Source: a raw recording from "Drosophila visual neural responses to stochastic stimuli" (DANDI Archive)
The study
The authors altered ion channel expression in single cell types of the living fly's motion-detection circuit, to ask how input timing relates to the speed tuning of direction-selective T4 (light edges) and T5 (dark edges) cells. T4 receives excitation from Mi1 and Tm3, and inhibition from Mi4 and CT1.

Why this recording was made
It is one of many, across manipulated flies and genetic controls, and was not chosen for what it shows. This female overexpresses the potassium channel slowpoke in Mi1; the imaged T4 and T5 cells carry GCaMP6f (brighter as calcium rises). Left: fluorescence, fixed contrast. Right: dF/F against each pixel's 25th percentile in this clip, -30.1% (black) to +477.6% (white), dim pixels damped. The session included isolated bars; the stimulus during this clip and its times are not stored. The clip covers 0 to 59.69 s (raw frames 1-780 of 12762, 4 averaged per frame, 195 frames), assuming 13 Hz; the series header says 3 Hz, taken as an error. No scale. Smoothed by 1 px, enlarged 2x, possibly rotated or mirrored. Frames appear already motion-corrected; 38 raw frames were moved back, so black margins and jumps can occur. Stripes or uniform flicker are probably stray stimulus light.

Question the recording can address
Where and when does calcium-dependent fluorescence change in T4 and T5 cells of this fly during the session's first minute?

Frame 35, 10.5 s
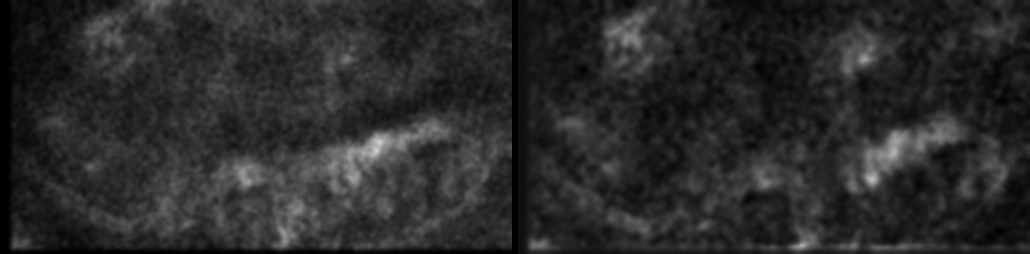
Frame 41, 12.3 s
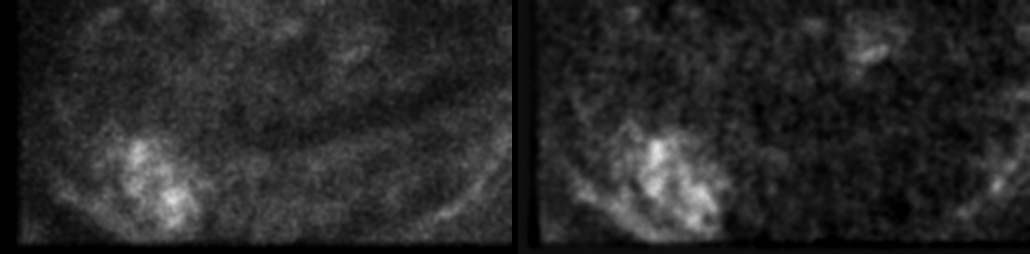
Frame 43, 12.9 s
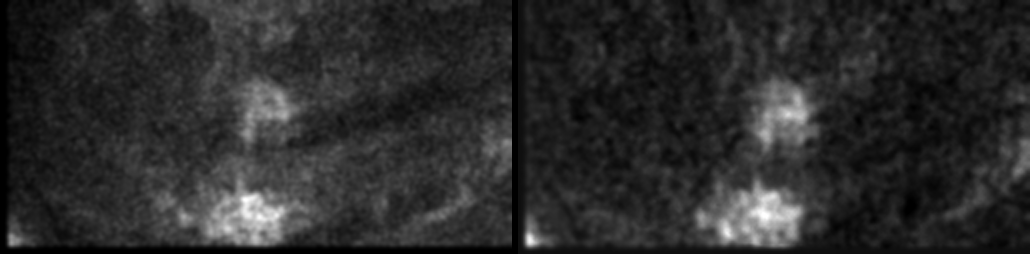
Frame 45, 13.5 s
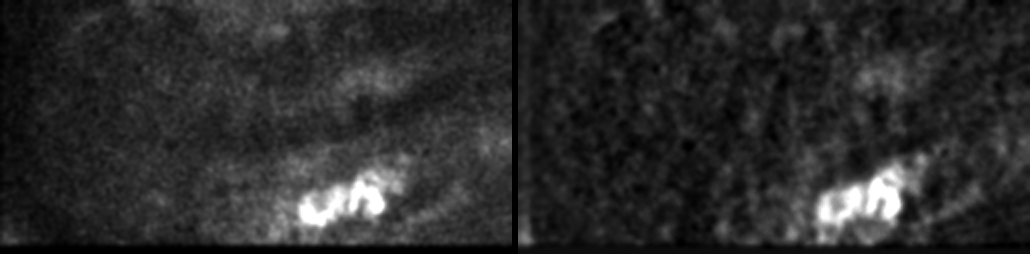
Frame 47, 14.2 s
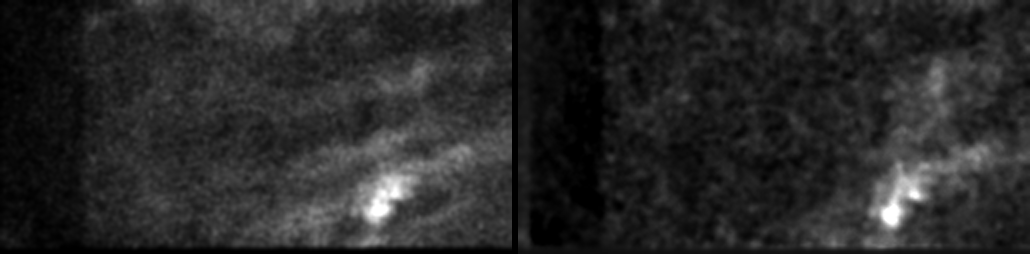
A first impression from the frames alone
The opening band response may be a partial inward sweep, so each roughly 12.3 s cycle would have an 'inward' slot followed about 2-3 s later by an 'outward' slot. Seen: the band beside the gap is lit toward the border at 10.2-10.5 s, then a compact cluster further inward at 10.5-11.7 s. The band positions match the inward sweeps at 33.8-34.2 and 46.5 s, about two and three cycles later, and the pattern returns near 59 s, about four cycles later. The outward sweeps (12.3-14.2, 24.3-26.5 s) come later in the cycle. The notes treat 9.2-11.7 s as a separate local event. Inference: the same two slots recur, but the dominant one changes: both in cycle 1, mainly outward in cycle 2, inward in cycles 3 and 4. This could mean bars of different contrast, direction or speed, or a gated response. The repeat near 59 s could mark a four-epoch stimulus set.

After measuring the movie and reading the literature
The opening glow is not a clear sweep
In a fly's motion-sensing brain area, an early glow has some inward order along one band but lights patches elsewhere at the same time, so it is not a clear inward wave; the reversing waves that follow come at similar times in the five other flies opened, with and without the Mi1 manipulation, and so probably follow the visual display.

Not run: folding the whole session and comparing with stimulus times, because neither is available. The cause of every event below is therefore inferred.

T4 and T5 axons are arranged by place and by preferred direction. A crossing bar should send a calcium wave along a layer and reverse order when the bar reverses. This clip shows two outward waves from about 12 and 24.3 s and two inward from about 33.5 and 45.8 s, stronger in different bands. Each pair is 12.3 s apart; peak times agree within pairs (rho 0.95, 0.78) and oppose between directions (-0.94).

The finding calls the 10-11.7 s glow a partial inward wave. The glow is real, and one test came out against my first reading: in the gap-side band its order follows the inward wave, rho 0.80 [0.37, 0.86], at three band widths. But its slope is half that of a true wave (0.52 [0.18, 0.62]), two patches carry it, and order inside the middle patch is reversed. The far band (-0.29 [-0.64, 0.35]) and the rest of the field show no inward order, and distant patches light together. I put a partial sweep at about 30%. Averaging leaves the patch delay under two frames. Measured shifts (at most 3.4 display px) are too small to make the patches; focus change is unmeasured.

The return near 59 s holds once, truncated: r = 0.74 with 9.2 s, 0.34 and 0.19 with the inward waves. A four-epoch set of about 49 s fits this fly. Among others, the end block best matches the opening in 2 of 5, and opening activity exceeds the quiet maximum in 2 of 5. Both slots are clearly filled in 2 of 4 cycles, not all.

The waves are shared. Order reverses in 5 of 5 other movies, though in other4 the slope interval includes zero. Activity timing matches in 4 of 5 (r 0.44-0.80; p 0.036 allowing small lags), the strongest being another Mi1-slowpoke fly; the four include a CT1 cacophony RNAi fly and one genetic control, while the second control is not significant (0.31, p 0.12). Within-pair order is weak in some of these movies. A common display sequence fits better than a rhythm or a gate from slowpoke in Mi1.

The opening event may be an epoch start, bar appearance, light change, vertical motion or partial sweep; I cannot choose. Flash responses in T4/T5 are reported as weak in controls. The source paper could not be read. The nearest paper opened is PMC8769539; nothing beyond this clip's timing is new.

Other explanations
(a) Partial inward sweep by a weaker, faster or different-contrast bar (about 30%): for, gap-side order rho 0.80 [0.37, 0.86] at three band widths; whole-field order could be diluted by other layers; static maps of opening and in1 overlap, r = 0.59; some other movies show inward-like order. Against, two patches carry it, reversed slope inside the middle patch, no detectable order in the far band, x 440-510 mostly unlit, x < 130 weakly lit.
(b) Horizontal bar moving vertically, within the best explanation (about 20%): for, broad simultaneous spread. Against, its gap-side patches share sites with horizontal sweeps; slice orientation unknown.
(c) Full-field light change, also within it (about 15%): for, median and 10th-percentile fluorescence rise at 9-10, 33-34 and 58-59 s. Against, changes are patchy; those percentiles include tissue signal; controls in PMC13211874 hardly responded to full-field flashes.
(d) Tissue motion or focus change (about 5% for the event): residual shift was median 2.6 and at most 3.4 display px in the opening, against patches tens of px wide; up to 10-13 px in the sweeps. Activity can bias this estimate and z motion is unmeasured. The lower-left arc, lit from 7.7 s, could still be motion.
(e) Spontaneous rhythm or Mi1-slowpoke gating (under 5%): against, similar times in two flies without Mi1-slowpoke (other4, other5).

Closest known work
Nearest: PMC8769539 (passages opened): GCaMP6f in T4/T5 axons, retinotopic, ON and OFF edges in up to eight directions. Same: retinotopic motion responses. Differs: edges at 20 deg/s; no isolated-bar cycle in the passages read. Left as new: only this clip's timing and the opening event, whose cause is unknown; no new biology.
PMC5582866 (passages opened): T4/T5 subtypes prefer four cardinal directions and project to four lobula plate layers. Same: opposite directions favour different bands. Differs: local apparent motion.
PMC5047565 (passages opened): topographic maps of T4/T5 terminals for cardinal and diagonal grating motion. Differs: gratings.
PMC13211874 (passages opened): T4/T5 hardly respond to full-field flashes in controls, T4 responds strongly when C2 or C3 are blocked. Relevant to reading the opening event as a flash. Differs: other manipulation.
PMC7069908 (passages opened): review of the circuit.

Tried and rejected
Centroid or x-profile slope alone: inward slope for the opening event (r -0.83), driven by two patches. First pixel comparison let peaks sit at window edges, mixing in the outward sweep's start; it gave open-in1 rho 0.46, 0.80 and 0.52 in other4, other5 and other6 and 0.07 in main; a check excludes edge peaks (0.44, 0.73, 0.04, 0.08). Whole-field order alone is an unfair test of a band claim, so a check tests each band with a block bootstrap. Whole-movie 12.3 s lag correlation is low (0.078 in main), as expected when directions change between cycles 2 and 3, so it does not by itself support a repeating pattern. 48.9 s is not a peak in the other movies' whole-movie correlation (-0.224 to 0.095). Stray-light timing could not be isolated from tissue signal.
Processing: 4-frame averaging (0.31 s steps) blurs the 0.52 s patch delay to under two frames. The dF/F baseline is taken within the clip, which scales brightness but cannot set peak order. The excerpt holds just one truncated 49 s repeat. A single plane cannot exclude z motion.

